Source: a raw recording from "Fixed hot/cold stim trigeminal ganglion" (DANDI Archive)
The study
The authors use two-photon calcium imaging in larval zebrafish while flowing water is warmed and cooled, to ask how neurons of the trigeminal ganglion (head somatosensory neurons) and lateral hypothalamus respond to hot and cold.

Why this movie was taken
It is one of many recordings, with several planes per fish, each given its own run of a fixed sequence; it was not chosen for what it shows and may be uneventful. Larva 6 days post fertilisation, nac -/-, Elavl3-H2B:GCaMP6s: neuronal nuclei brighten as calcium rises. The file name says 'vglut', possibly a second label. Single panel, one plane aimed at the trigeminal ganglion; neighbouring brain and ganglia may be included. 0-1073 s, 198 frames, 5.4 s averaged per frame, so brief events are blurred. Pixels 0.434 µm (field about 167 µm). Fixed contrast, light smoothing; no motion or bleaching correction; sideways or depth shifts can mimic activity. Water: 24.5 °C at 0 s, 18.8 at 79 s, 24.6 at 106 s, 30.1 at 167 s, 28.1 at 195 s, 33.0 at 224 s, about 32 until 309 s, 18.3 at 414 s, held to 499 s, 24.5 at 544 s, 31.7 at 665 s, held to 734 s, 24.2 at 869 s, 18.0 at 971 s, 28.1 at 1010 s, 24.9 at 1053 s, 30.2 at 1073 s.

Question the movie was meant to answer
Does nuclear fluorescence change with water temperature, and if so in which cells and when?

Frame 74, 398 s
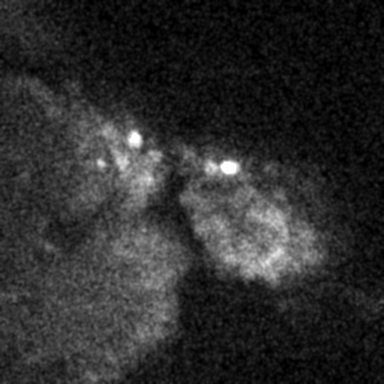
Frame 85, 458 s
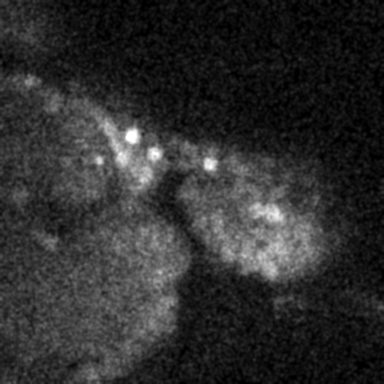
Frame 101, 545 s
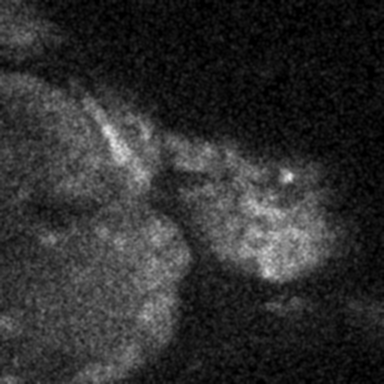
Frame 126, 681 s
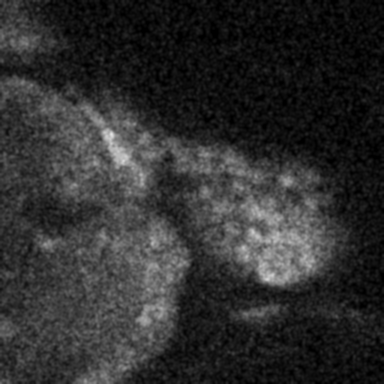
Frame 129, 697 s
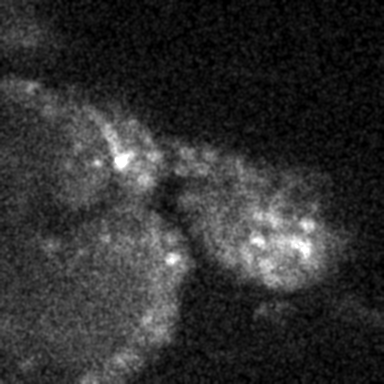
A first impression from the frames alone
The same cold-responsive neuron turns on at a warmer temperature when cooling is faster. Seen: this cell emerges at about 27 °C and is very bright near 24 °C (354-376 s) in the fast fall from 32 °C. In the slower first cooling it lights only from 54 s, and in the slow last cooling it is only dim at 795-822 s and very bright near 20 °C (910 s). Known: indicator lag should push apparent onset to colder water when cooling is fast, the opposite of what is seen. Inference: the cell may weigh rate or size of the temperature drop, or recent warm history, as well as absolute temperature. The start temperature also differs between ramps.

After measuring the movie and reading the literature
A fish cold-sensing neuron without one fixed threshold
One head sensory neuron in a young zebrafish lit up at about 26–30 °C when water cooled from 32 °C, but only at about 20–23 °C when it cooled from 24 °C, in two of three recordings of its position, so it does not follow one fixed cold temperature.

Two tests came out against the simplest story. Onset does not order by cooling rate: three coolings at 0.10 °C/s start the response at 21.1, 26.8 and 21.1 °C. And no single model of adaptation survives: held-out prediction favours a set point in the main movie (0.75) but absolute temperature plus rate in plane 4 (0.50, set point -0.37). A controlled test, one rate from several starting temperatures, was not in the stimulus.

What is seen is this. A neuron at the front margin of the trigeminal ganglion lights at 26-27 °C when water cools from 32 °C and at 20-21 °C when it cools from 24 °C. It fades during slow cooling after the late step, then lights again as cooling steepens. A cell at the same place in plane 4, a separate run, does likewise: 29.9 and 26.6 °C against 21.7 and 22.7 °C. At that position in plane 2 the shift is only 1.0 °C. A fixed threshold fails in both runs where the shift is seen (R2 0.13-0.17; held-out below 0).

Across the five recordings analysed, only 10 of 34 responding ROIs could be compared: 8 of 10 shift warmer by more than 2 °C, 2 do not. After removing two ambiguous ones, 5 of 6 distinct cells in two fish shift, one is the cell here and four are in fish 59; a neighbour, B, does not. For cells silent at 24 °C, the direction is forced by the stimulus, so the count argues against fixed thresholds and does not prove adaptation. Fish-59 cells often miss the slower step or the last cooling, which points to rate dependence or unreliability.

Could the recording produce it? Averaging 5.4 s blurs onset by at most about 0.8 °C at 0.15 °C/s, far below the shift. Saturation hides peak heights, not onset. A single plane is the real danger: depth moves with temperature and tracks this cell (r 0.55). At matched depth in the main movie the cell is still 1.7-3.2 times brighter at 27.7-25.3 °C in the second cooling than at cooler temperatures elsewhere, but few frames match, and in plane 4 matching is weak. Two stacked neurons also remain possible.

I infer that onset depends on recent thermal history; cause and mechanism are untested. Mammalian cold endings are known to signal change and to adapt (PMC4591370). What is left as new is a tentative fish example; no source paper was found.

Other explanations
(a) Depth: real modifier (r 0.55 main), can affect onset and switch-off; as sole cause about 8%. Against: matched-depth main frames and repetition in plane 4 and fish 59, where the 348-354 s onsets precede the fall of the structure correlation (0.92-0.91). For: plane 4 matching is weak, and plane 2 lacks the shift.
(b) Two neurons at one position, one for warm and one for cold starts: about 12%. Against: centroids within about 2 px. For: axial resolution unknown, plane 2 shows only the cold onset at this position, and plane 1 shows blended neighbours.
(c) Rate detector with threshold and lag: not excluded, about 20%; rate generalizes worse than a set point in main but equally badly in plane 4.
(d) Absolute temperature plus rate: about 20%; best held-out model in plane 4, fails in main.
(e) Fixed threshold: rejected in both runs (R2 0.13-0.17; held-out below 0).
(f) Skin-temperature lag: not measured; a fixed lag cannot give 6 °C between equal-rate ramps, where it shifts all onsets alike.

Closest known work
Nearest opened: PMC4591370 (passages), mouse corneal cold endings and a TRPM8 desensitization model: cold endings detect change, respond transiently to cooling, adapt, and depend on rate. Same: phasic, adapting response. Different: mammal, nerve endings; no onset comparison from two holding temperatures in passages read. PMC7153793 (passages), review: mice respond to the difference from floor temperature, attributed to PLC and TRPM8 desensitization (Brenner 2014, PMC4197096, could not be opened). PMC5059653 (passages): theory of phasic mammalian cold receptors. PMC11273221 (passages): review of cold channels; no fish case in passages returned. Left as new: only the single-neuron observation in larval zebrafish trigeminal ganglion.

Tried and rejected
Rejected: fixed threshold; 'faster cooling' as the ordering variable; depth as sole cause in the main movie. Withdrawn from my first version: set point as the best-supported single model; depth-free plane-4 onset; plane 1 as untestable (it has an ambiguous cell). Measurements against my reading: B (210,165) no shift (0.8 °C); plane 2 at the cell's position 1.0 °C; 24 of 34 responding ROIs not comparable; in fish 59 only 1 of the 4 shifted cells (265,191) lights in the slower warm step at base+0.25, and two of the four are silent in the last cooling from 24 °C although they responded in the first, so responses are unreliable or rate-dependent. One fish-59 cell (231,183) also fires at about 185 s and 1060 s outside strong cooling. A fourth fish-59 cell in my first version, (111,119), lies in the medial cell group, outside the ganglion box; the fixed-box count replaces that selection. C (209,151) is bright near 24 °C early and late but silent as water passes 24 °C in the second cooling. Missing test: one rate from several starts, several rates from one start, volumetric imaging; cannot be run here.

